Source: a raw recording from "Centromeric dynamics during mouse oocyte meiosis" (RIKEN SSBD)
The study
The collection holds confocal time-lapses of mouse oocytes in meiosis, on SUMO, PIAS ligases, Sgo2 and PP2A at centromeres, and on centromeric cohesion.

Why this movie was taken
It is one of several recordings of oocytes expressing a dominant-negative PIAS tethered to kinetochores through a Rec8 fragment and CENP-C. Here the fragment is, by its name, non-cleavable (nc); sister files use a fragment named as cleavable. Left panel: fluorescence, green is mNeonGreen on the fusion, magenta is H2B-mCherry (chromosomes); maximum projection of 10 planes 2.6 µm apart, so depth is lost and anything outside the stack is missed. Right panel: transmitted light, middle plane only. The field is 30 µm (0.119 µm per pixel), so only part of the oocyte may be in view. 161 frames, about 5.86 min apart, 0 to 937.1 min; 19 are missing and black. The stage at the first frame is not recorded, and no treatment times are given. Whole-field jumps are probably re-centring. Images are smoothed, gamma 0.8, with fixed contrast per channel, so weak green may be mostly background; bleaching is uncorrected. The recording was not chosen for what it shows and may be uneventful.

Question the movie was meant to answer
In an oocyte expressing this non-cleavable fusion, where is the green signal, and how do it and the chromosomes behave over time?

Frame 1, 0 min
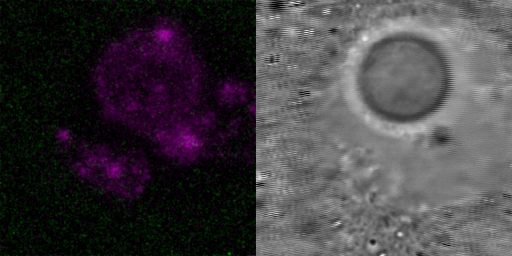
This is a fully grown mouse oocyte still in prophase I, with its germinal vesicle intact. The smooth nucleoplasm lies against granular cytoplasm, and it holds a compact nucleolus about 10 µm across, with a smaller dark body beside it that is probably a second nucleolus. H2B-mCherry shows chromatin wrapped over the large nucleolus, with brighter clumps on its surface and separate masses elsewhere in the nucleus. The clumps are probably chromocentres of clustered pericentromeric heterochromatin. Chromatin around the nucleolus is typical of oocytes that have largely silenced transcription and are competent to mature, though a projection cannot show how complete the rim is.

In normal meiosis, the envelope breaks down, bivalents condense and a spindle aligns them. Separase then cleaves Rec8 cohesin on chromosome arms, releasing homologs, while Sgo2–PP2A protects centromeric Rec8 so sister chromatids stay together until meiosis II. PIAS ligases attach SUMO to target proteins. Here CENP-C should carry a dominant-negative PIAS to kinetochores, and the non-cleavable Rec8 linker should keep it there even after separase acts, testing local SUMOylation.

The mNeonGreen fusion shows no foci above scattered background, so it is either not yet abundant or not detectably concentrated at centromeres.

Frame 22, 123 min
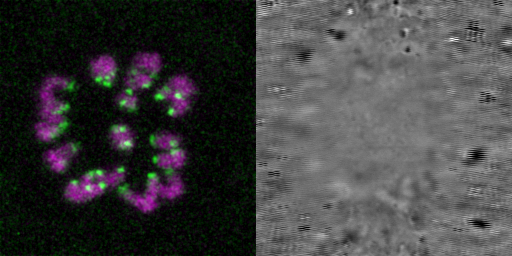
The oocyte has resumed meiosis and reached prometaphase I. By 18 min the nucleolus is gone, and by 23 min the clear nucleoplasm is too and the chromatin has collapsed into one mass, so the germinal vesicle has broken down. Condensation then resolves the mass into separate bivalents, mostly between 41 and 82 min.

The fusion is still undetectable on chromatin at 18 min, forms faint foci at 23 min and is bright by 41 min, often at chromosome tips, where mouse telocentric chromosomes carry their centromeres. CENP-C targeting therefore seems to work. In sister oocytes whose envelopes break down later, foci also appear only just after the nucleolus goes, so the likely trigger is fusion reaching chromatin once the envelope opens; continuing translation could add to the rise. Weaker signal also coats whole chromosomes, peaking at about 47–59 min and roughly halving by 123 min, while the foci keep their contrast. The fusion thus becomes more restricted to centromeres.

From 82 min the bivalents spread into a ring, most with centromeres facing inward and arms outward, and one bivalent remains near the middle. This resembles the prometaphase belt known in mouse oocytes, where chromosomes surround a young spindle. Microtubules are unlabelled, but the smooth, organelle-poor central region fits one. The bivalents look intact, with no homolog separation.

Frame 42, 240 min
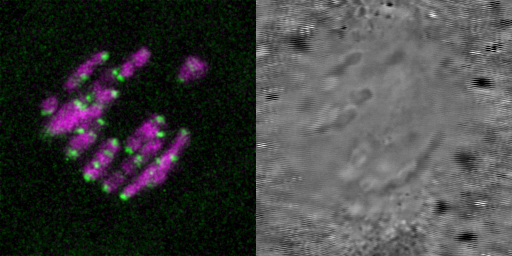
Most bivalents have become bioriented: their homologous centromeres are now being pulled toward opposite spindle poles. From 141 to 199 min the belt loosens as bivalents shift and turn, with the fusion still marking their centromeres. By 223 min most have swung into parallel and lengthened, and by 240 min many carry fusion foci at opposite ends with continuous H2B-labelled chromatin between them. Their shared direction reveals the axis of the unlabelled spindle, whose smooth region excludes granular cytoplasm. Kinetochore microtubules probably supply the pull, while arm cohesion distal to crossovers holds the homologs together.

This is still late prometaphase, not anaphase, because the bivalents are staggered along the axis and have not formed a tight plate. One compact bivalent lies well apart, toward one pole side, and probably lacks bipolar attachment. The longest rods may be overlapping bivalents or unusually stretched ones; without a control, the stretching cannot be attributed to the dominant-negative PIAS.

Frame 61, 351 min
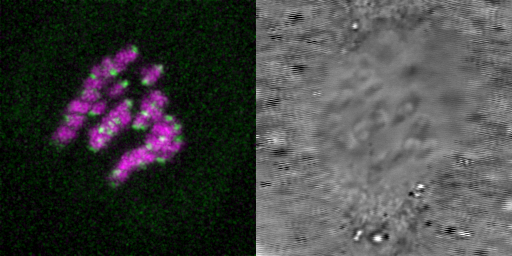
The oocyte is still in meiosis I, with bioriented bivalents held under tension but not settling into a tight plate. The outlying bivalent is no longer separate by 258 min, so it has probably joined the others, perhaps carried in along spindle microtubules. By 293 min the bivalents crowd into a more compact, still ragged band across the spindle. That gain does not last: from 334 to 351 min gaps reopen and bivalents are again staggered along the axis, some appearing end to end. Kinetochores are therefore still moving or readjusting their attachments, although a tilted, ring-shaped plate would look similarly spread in projection.

The fusion still marks centromeres, with many foci at bivalent ends, and no set of homologs moves poleward, so arm cohesion evidently holds. About 5.5 hours after envelope breakdown, this is not late for anaphase I in mouse oocytes. Poor alignment could reflect PIAS interference or simply expression or imaging stress; this movie alone cannot distinguish them.

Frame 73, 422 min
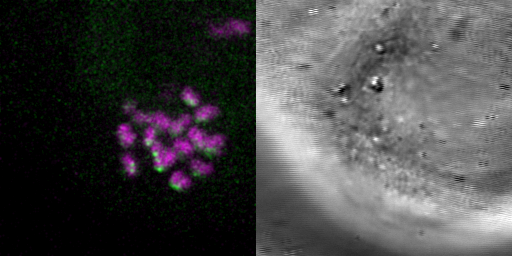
The oocyte has entered anaphase I: homologs have separated and are moving to opposite poles. Up to 398 min the bivalents gather into a closer group and shift toward a common, steeper axis without forming a tight plate. By 410 min many short bodies replace the long rods, probably homologs coming apart, and at 416 min they stand clear of one another. At 422 min one spread set lies near the cortex and a second chromatin mass, cut off by the field edge, lies about 15 µm away.

Separase activation after spindle-checkpoint release would explain this abrupt loss of arm cohesion, about 6.6 hours after envelope breakdown. The imperfect alignment therefore did not prevent anaphase. The set near the cortex is probably destined for the first polar body, though none has formed yet.

The fusion remains on separated chromosomes, some with paired foci that may be sister centromeres. The foci lose about half their contrast between 398 and 416 min and partly regain it at 422 min, so depth probably contributes to the dip. In two sister recordings with the cleavable version, foci fall to about a third or less as homologs separate and stay low. Persistence here therefore fits a linker that separase does not cut, although so few oocytes do not prove it.

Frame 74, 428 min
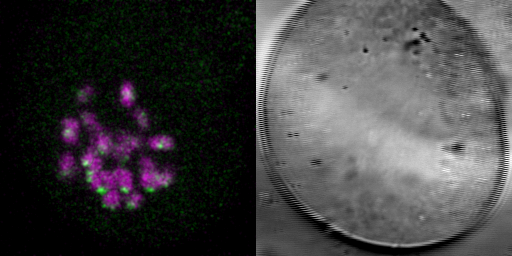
The oocyte is now extruding its first polar body around the homolog set that was near the cortex. In under 6 min the gently curved cortex has become a rounded bulge about 28 µm wide, far smaller than a whole mouse oocyte (typically 70–80 µm), and it narrows toward the egg side. That narrowing is probably the ingressing cleavage furrow, driven by cortical actomyosin, though abscission is not visible.

The other homolog set is no longer seen. The field jumped, but the shift of the visible set alone would have kept its partner in view, so the two have probably moved farther apart, or the partner has left the stack.

Many brighter fusion foci sit on the sides of chromosomes facing the outer end of the bulge, as expected if kinetochores lead and arms trail. The set is still spread into separate bodies rather than clumped. They are probably sister pairs, but the projection cannot exclude some early sister separation.

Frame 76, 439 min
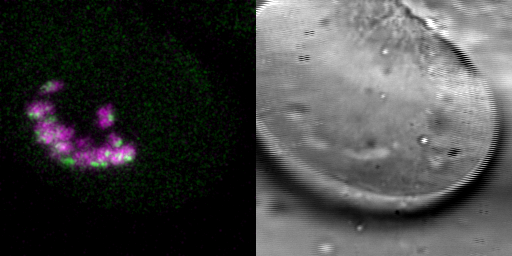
The homolog set going to the polar body is finishing its anaphase I movement and drawing into a compact curved plate. At 428 and 433 min its chromosomes were scattered along the direction of travel over about 15 µm. By 439 min nearly all the trailing ones have caught up, forming a crescent a few micrometres thick whose convex side faces the bulge's outer cortex. A change of viewing angle as the bulge grows could exaggerate this flattening.

Many of the brightest fusion foci now line that convex side, strengthening the view that kinetochores lead toward the pole. One chromosome, with its own focus, remains several micrometres behind. It is probably a laggard with a late or weak attachment, though it could be part of a tilted ring.

The cortex now folds inward sharply on one flank of the bulge's base, beside granular cytoplasm, supporting an ingressing furrow. The other side is out of view, so closure cannot be judged, and the partner set remains unseen.

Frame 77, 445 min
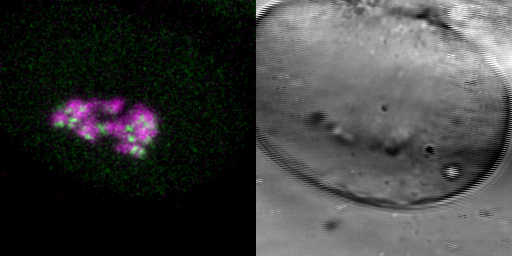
The polar-body homolog set is ending anaphase I and gathering into a tighter group as cytokinesis proceeds around it. In one interval the open crescent has become a shorter, thicker cluster around a small chromatin-poor gap, resembling a tilted ring. The laggard no longer stands apart. It has either caught up or was part of a ring seen from another angle, so a persistent segregation error looks less likely. The set also lies a little farther from the outer cortex, perhaps as poleward pull relaxes, although rotation of the bulge could produce the same shift.

The fusion remains in discrete foci, many still on the outer-facing side but others within the cluster. Centromeres therefore still carry it more than 20 min after homolog separation became visible.

The bulge is now a broad oval whose margin curves inward on both flanks toward the egg side, as expected if the furrow is narrowing the neck. Its base lies at the edge of view, so abscission cannot be judged.

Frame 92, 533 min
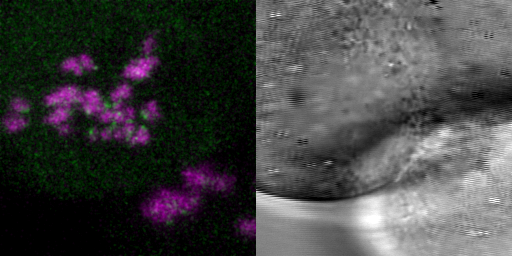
The first meiotic division has now made two compartments, and their chromosomes stay condensed, as expected when a mouse oocyte enters meiosis II without rebuilding a nucleus. The polar-body set is compact until 469 min, within a nearly complete oval, and then breaks up. By 480 min a few bodies bearing bright fusion foci lie up to about 13 µm from its centre on the egg-facing side, mostly within the polar body's outline. The set loses about as much H2B signal as these bodies carry, so they probably came from it and not from the egg. A reorganising spindle could pull them out, but whether they are dyads or single chromatids cannot be told. At 521 min a second set appears across the cell boundary.

At 533 min that set lies scattered in granular cytoplasm with brighter diffuse fusion, while blurrier, clumped chromatin lies outside. The scattered set is therefore very probably the egg's, in prometaphase II, and the clumped one the polar body's. Dispersal could reflect an immature or faulty spindle.

In the polar-body set, focus contrast falls by about 70% between 469 and 510 min while H2B falls by about a quarter. That is too quick for the gradual bleaching possible in earlier hours; loss from centromeres, fewer overlapping foci as the set spreads, or defocus could explain it. The egg's foci are similarly weak by 533 min.

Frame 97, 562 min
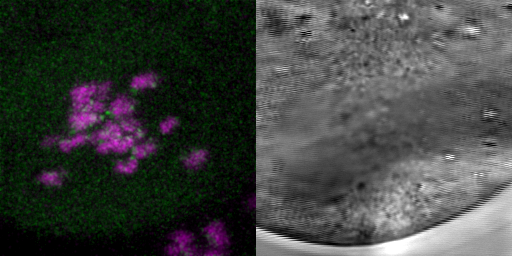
The egg's chromosomes are gathering, but not aligning, as expected if a meiosis II spindle is still capturing them. By 556 min the scattered set has drawn into a broad central cluster with no plate. Several small bodies remain on different sides at 562 min, the farthest about 11 µm from the cluster's centre and 3 µm clear of its edge. They are probably dyads not yet bioriented, or possibly single chromatids, which lack a sister and cannot biorient stably. The projection cannot tell these apart. A smoother band of cytoplasm around the cluster may be the spindle region.

The second set lies beyond the egg's smooth, broadly curved cortex, and a rounded outline beside the egg at 539 min overlaps part of it. This strengthens its identification as polar-body chromatin. It remains clumped, though its lobes separate or rotate by 556 min.

The fusion still marks a few centromeres, including that of an isolated chromosome at 539 min and a bright spot in the cluster at 562 min. It has therefore dimmed since 492 min without being lost entirely.

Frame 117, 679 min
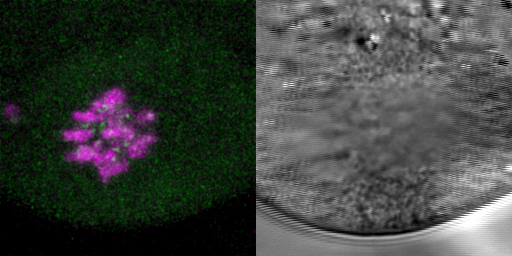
The egg's chromosomes are congressing in what is probably late prometaphase II, but they do not form a true metaphase plate. At 580 min they spread around open gaps, and through 638 min isolated bodies keep appearing on either side. By 662 min most have gathered into a cluster about 11 µm across, which persists at 679 min. Several rods now lie parallel, and the smooth region around them extends the same way, roughly parallel to the nearby cortex. This suggests a bipolar spindle, with microtubules aligning the chromosomes.

A dim, small body appears on one flank at 656 min and, apart from one frame at 662 min, stays there to 679 min, about 5 µm from the cluster's edge and 11–13 µm from its centre. It could be a misaligned dyad or a single chromatid, which would lack a sister to pull against, and part of it may lie out of the stack. Where it was before 656 min cannot be established.

Weak fusion foci persist, several at rod ends facing the cluster's interior, so some centromeric binding has lasted into meiosis II. The polar-body chromatin is out of view after 586 min.

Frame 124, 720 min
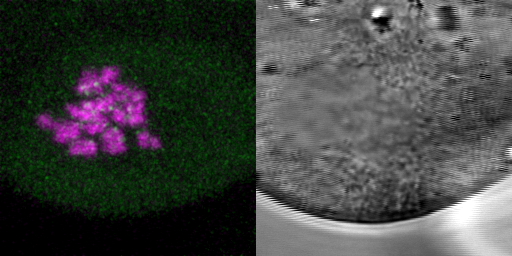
The egg still appears to be in prometaphase II: its chromosomes are being rearranged but neither settle into a stable plate nor enter anaphase. The dim outlier, probably the same body throughout, moves inward mainly between 685 and 703 min, lingers near the cluster, and touches its edge by 720 min. Capture by spindle microtubules would explain this, and its approach shows it was not permanently lost. Meanwhile, from 709 min another chromosome stands slightly apart on the opposite side.

At 685 min the group forms a rosette with arms outward around an open centre; it is broken into irregular clumps by 703 min. Such a rosette could be a chromosome ring seen near its spindle axis, so rotation may explain part of the change. This weakens my earlier reading of the spindle's direction and my certainty that no plate formed.

Faint fusion foci persist, several facing the cluster's interior, so centromeric binding continues. Sister separation cannot be resolved.

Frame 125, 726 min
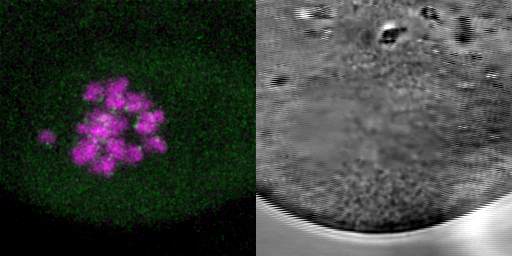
The egg remains in prometaphase II, and the outlying chromosome has not been stably incorporated. After touching the cluster at 720 min, the small body now stands about 2 µm clear of it. Allowing for the field jump, both the body's outward movement and the retreat of the cluster's near edge seem to open this gap, though rotation could contribute. Its earlier approach was therefore not lasting alignment, and the contact may have been only overlap in projection. An unstable or one-sided microtubule attachment would explain this, in either a dyad that is not bioriented or a lone chromatid.

The body carries a faint fusion focus at one edge, so its centromere is present, but the signal cannot show whether there is one sister or two.

The remaining chromosomes loosen around open gaps, several with foci facing inward, again resembling a tilted, incomplete ring within the smooth, spindle-like region. Nothing suggests coordinated anaphase II separation.

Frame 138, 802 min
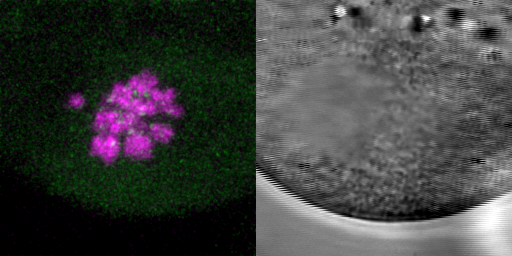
The egg is still cycling chromosomes in and out of alignment in meiosis II, about 6.3 hours after homologs separated. Normal mouse eggs usually hold a metaphase II plate by then. The small outlier first swings out to about 5 µm from the group's edge at 732 min and then drifts back. At 750 min two small bodies lie on that side of the group and another on the opposite side. By 779 min both flanks have been drawn in and several rods lie parallel, but a small body stands clear again by 802 min.

The rods at 779 min and the outliers share an axis roughly parallel to the nearby cortex, which revives my earlier reading of the spindle's direction. The outliers are probably pulled toward one pole or the other without stable biorientation. The second body could be a dyad leaving the group or a sister split from the first; lone chromatids would explain the persistent instability, but depth or expression stress could contribute.

Faint fusion foci persist, including a bright one on a peripheral chromosome at 791 min. No coordinated anaphase II occurs, as expected if the egg is under cytostatic arrest.

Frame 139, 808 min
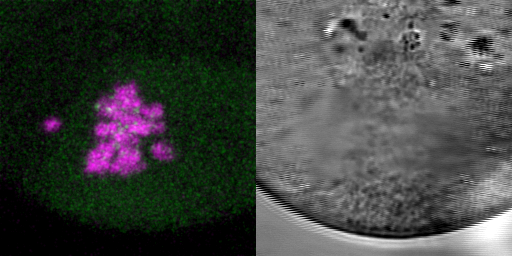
The egg's meiosis II spindle is drawing most chromosomes toward an equator, but at least one chromosome on each side stays out of the group. In under 6 min the main group narrows by only about 1 µm along the probable spindle axis, from about 11 to 10 µm, partly because a chromosome on its edge now stands apart. It stays about 12 µm long across that axis, so it is a thick, ragged mass and not a plate, with several rods parallel to the axis. Smooth cytoplasm flanks it on both sides, which fits a bipolar spindle lying along the cortex, though tilting could contribute.

The small outlier moves about 1.5 µm farther from the group. On the opposite flank, a larger body comes clear mostly because its neighbours retreat. Pull toward one pole without balanced opposition would explain the outlier. Its small size fits a single chromatid, but an end-on dyad is possible, and I see no clear fusion focus on it.

Weak fusion foci lie mostly inside the mass, as expected for centromeres near an equator. The mass has not split into two sets, so anaphase II has not begun.

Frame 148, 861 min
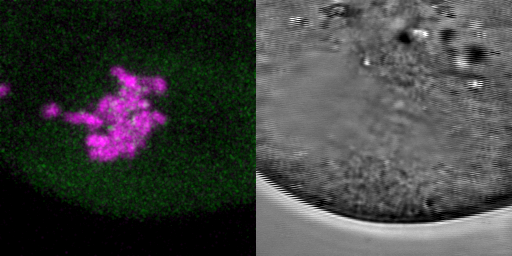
The egg still fails to hold a meiosis II plate, and by 826 min two small bodies lie on the same side of the main group. The farther one stays near the field edge, about 13 µm from the group's centre. It should have been in view at 808 min at that distance, so either the known outlier moved poleward while another chromosome left the group, or a body arrived from farther out. Both probably lie along the spindle axis, within smooth cytoplasm, as expected for chromosomes pulled toward one pole without balanced opposition. They could be dyads or single chromatids.

The opposite-flank body no longer stands apart by 826 min, so it has probably joined the group or overlaps it. Between 843 and 861 min a rod extends from the group to within about 1 µm of the nearer outlier, probably also pulled poleward. The compact band has thus become irregular.

Weak fusion foci remain within the group. With no split into two opposing sets, anaphase II is not apparent.

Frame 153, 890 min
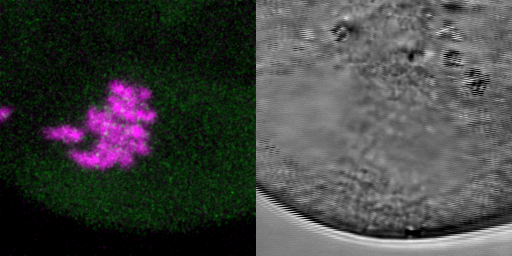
The egg remains in prometaphase II, its spindle capturing some chromosomes while others stay off the equator. The nearer outlier no longer stands apart at 867 min and has probably joined or overlapped the protruding rod. That flank stays unsettled: by 890 min a body about 5 µm long, perhaps the same two chromosomes end to end, lies just clear of the group. The far body stays about 13 µm out at the field edge, so it still seems not to have been brought to the equator.

On the opposite flank, a chromosome stands apart at 867 and 873 min with a fusion focus at its outer tip. A centromere leading away from the group is good evidence for a pull toward that pole. By 890 min this chromosome has rejoined the group, leaving that edge more even, so its attachment has probably been corrected, though overlap is possible.

Other weak foci lie mainly inside the group. No division into two sets is visible, so anaphase II has not begun.

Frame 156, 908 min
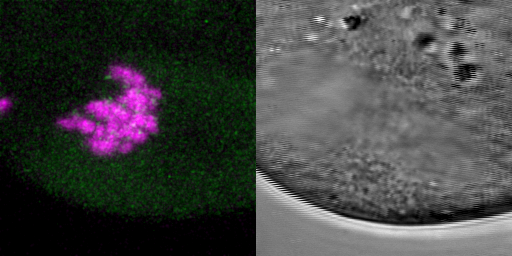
The egg is still correcting chromosome attachments in prometaphase II: one flank is being drawn in while another chromosome seems to come under pull toward the same pole. The body about 5 µm long that stood just clear of the group at 890 min closes its gap and touches the group from 902 min, moving inward by a little under 1 µm relative to the group. It still projects outward, so it has docked or overlaps rather than aligned.

At the group's deep end, away from the cortex, a chromosome becomes distinct by 902 min and forms a curved rod by 908 min. A fusion focus sits at its free tip, facing the outlier's pole. That centromere-first posture suggests kinetochore microtubules are pulling it, although rotation could expose it.

The far body remains about 13 µm out, which fits a persistent lack of balanced pull. Weak foci within the group show some fusion still bound, and no two-way split marks anaphase II.

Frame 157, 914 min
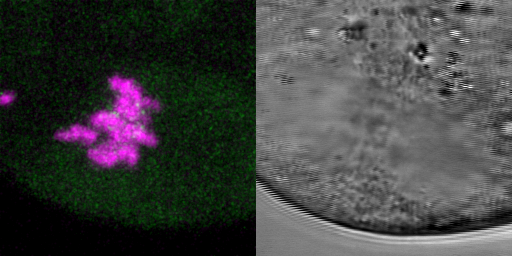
The egg remains in prometaphase II, and its chromosome group is loosening again rather than tightening towards a plate. Gaps open within the cluster, and two short rods now stick out on the flank opposite the docked body, where the edge was more even. Weak fusion foci lie near the inner ends of these rods. This suggests that arms are splaying outward from centromeres near the equator, not that kinetochores are pulling them to that pole, though rotation could also expose them.

The rod at the deep end has straightened, and the fusion focus at its tip is no longer visible. My inference of a centromere-first pull there is therefore weaker. The docked body keeps only narrow contact beside a new gap, so its incorporation is still unsettled.

The far body shifts about 2 µm away from the cortex relative to the group without closing the distance along the probable spindle axis, so it is not congressing. There is no split into two sets to suggest anaphase II.

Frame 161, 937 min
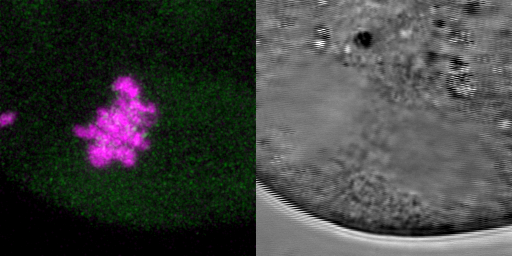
The egg ends the recording still in meiosis II, its spindle having drawn most chromosomes into a tighter group but not a complete plate. The docked body stays attached and its projection shortens, narrowing the group from about 12 to 10 µm along the probable spindle axis. Smooth cytoplasm flanks both sides, so the group probably lies near the equator, pulled towards both poles. Progress is uneven: a chromosome near the cortex protrudes at 920–925 min and then merges, and one at the deep end separates by 931 min but touches again at 937 min.

The far body remains about 13 µm out and drifts back towards the cortex relative to the group, so its earlier sideways shift was not progress. It still seems to lack balanced pull.

Weak fusion foci persist within the group, indicating some binding long after anaphase I. They stand out more clearly than in two sister oocytes with the cleavable version at this stage, which supports, without proving, resistance to separase. No coordinated anaphase II occurs in the 8.6 hours after homolog separation, consistent with cytostatic arrest. Detached chromosomes are common in three oocytes with the non-cleavable fusion, including this one, but rare in those two, so the poor alignment may be linked to the fusion staying on; its cause remains open.

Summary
Female meiosis separates homologs first, when separase cleaves arm cohesin, and holds sister chromatids together until meiosis II. This oocyte began in prophase I, and its germinal vesicle broke down by 18–23 min. Bivalents condensed between 41 and 82 min and formed a ring around a probable young spindle by 123 min. By 240 min many were bioriented, with centromeres at opposite ends, but they never formed a tight plate. Homologs separated between about 410 and 422 min. The set near the cortex entered a growing bulge at 428 min, centromeres mostly leading, and stayed clustered until 469 min; by 480 min part of it had scattered within the polar body. Two compartments were in view by 521 min. The egg's set stayed condensed and gathered unevenly on a meiosis II spindle. It never formed a plate, and outliers repeatedly left or failed to join it. At 937 min one body remained far from the group. No anaphase II was seen, consistent with cytostatic arrest.

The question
The movie answers this partly. The fusion is undetectable at centromeres until 18 min, faint on chromatin at 23 min, just after envelope breakdown, and bright from 41 min, often at chromosome tips; weaker signal along the arms then fades while foci stay. Foci mark opposite ends of bivalents at 240 min, stay bright on separated homologs to 480 min, dim by 510–533 min and remain weakly within the meiosis II group to 937 min. Diffuse cytoplasmic signal rises gradually through the recording, so it is probably unbound fusion more than autofluorescence. In two cleavable sister recordings, foci drop sharply as homologs separate and are fainter in meiosis II, which supports separase resistance here. Chromosomes complete a first division, then align poorly. With few oocytes and no control lacking the PIAS mutant, a PIAS effect is not established.

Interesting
1. Chromosomes keep escaping the egg's group, and one small body stays about 13 µm out from 826 to 937 min. Bodies stand clear of the group in 57–67% of meiosis II frames in three non-cleavable oocytes, including this one, against 4–10% in two cleavable ones. PIAS interference that persists into meiosis II could explain this; each body could be a one-pole dyad or a single chromatid. I am confident of misalignment, less so of the comparison, and not of identity. Chromosome spreads with kinetochore and microtubule staining, and a tethered fusion without the PIAS mutant, would test it.

2. Anaphase I began without a tight plate. The spindle checkpoint may tolerate imperfect alignment, as known in mouse oocytes, or be weakened here. Cleavable sister oocytes also have ragged meiosis I plates, so this is not specific to the non-cleavable linker; a checkpoint defect is speculative. Mad2 imaging, securin-degradation timing and a nocodazole challenge, against uninjected controls, would test it.

3. Focus contrast in the polar-body set falls by about 70% between 469 and 510 min, after staying bright for nearly an hour past homolog separation, although the linker should resist separase. The fusion may leave centromeres as the set disperses, or spreading and defocus may exaggerate the loss. I am fairly sure of the drop, not of its cause. Photobleaching recovery and a separate CENP-C marker imaged in full depth would test it. The bulge's width of about 28 µm is not unusual: control first polar bodies average 41–43% of oocyte diameter [PMC7341875], or about 29–34 µm for a 70–80 µm oocyte.

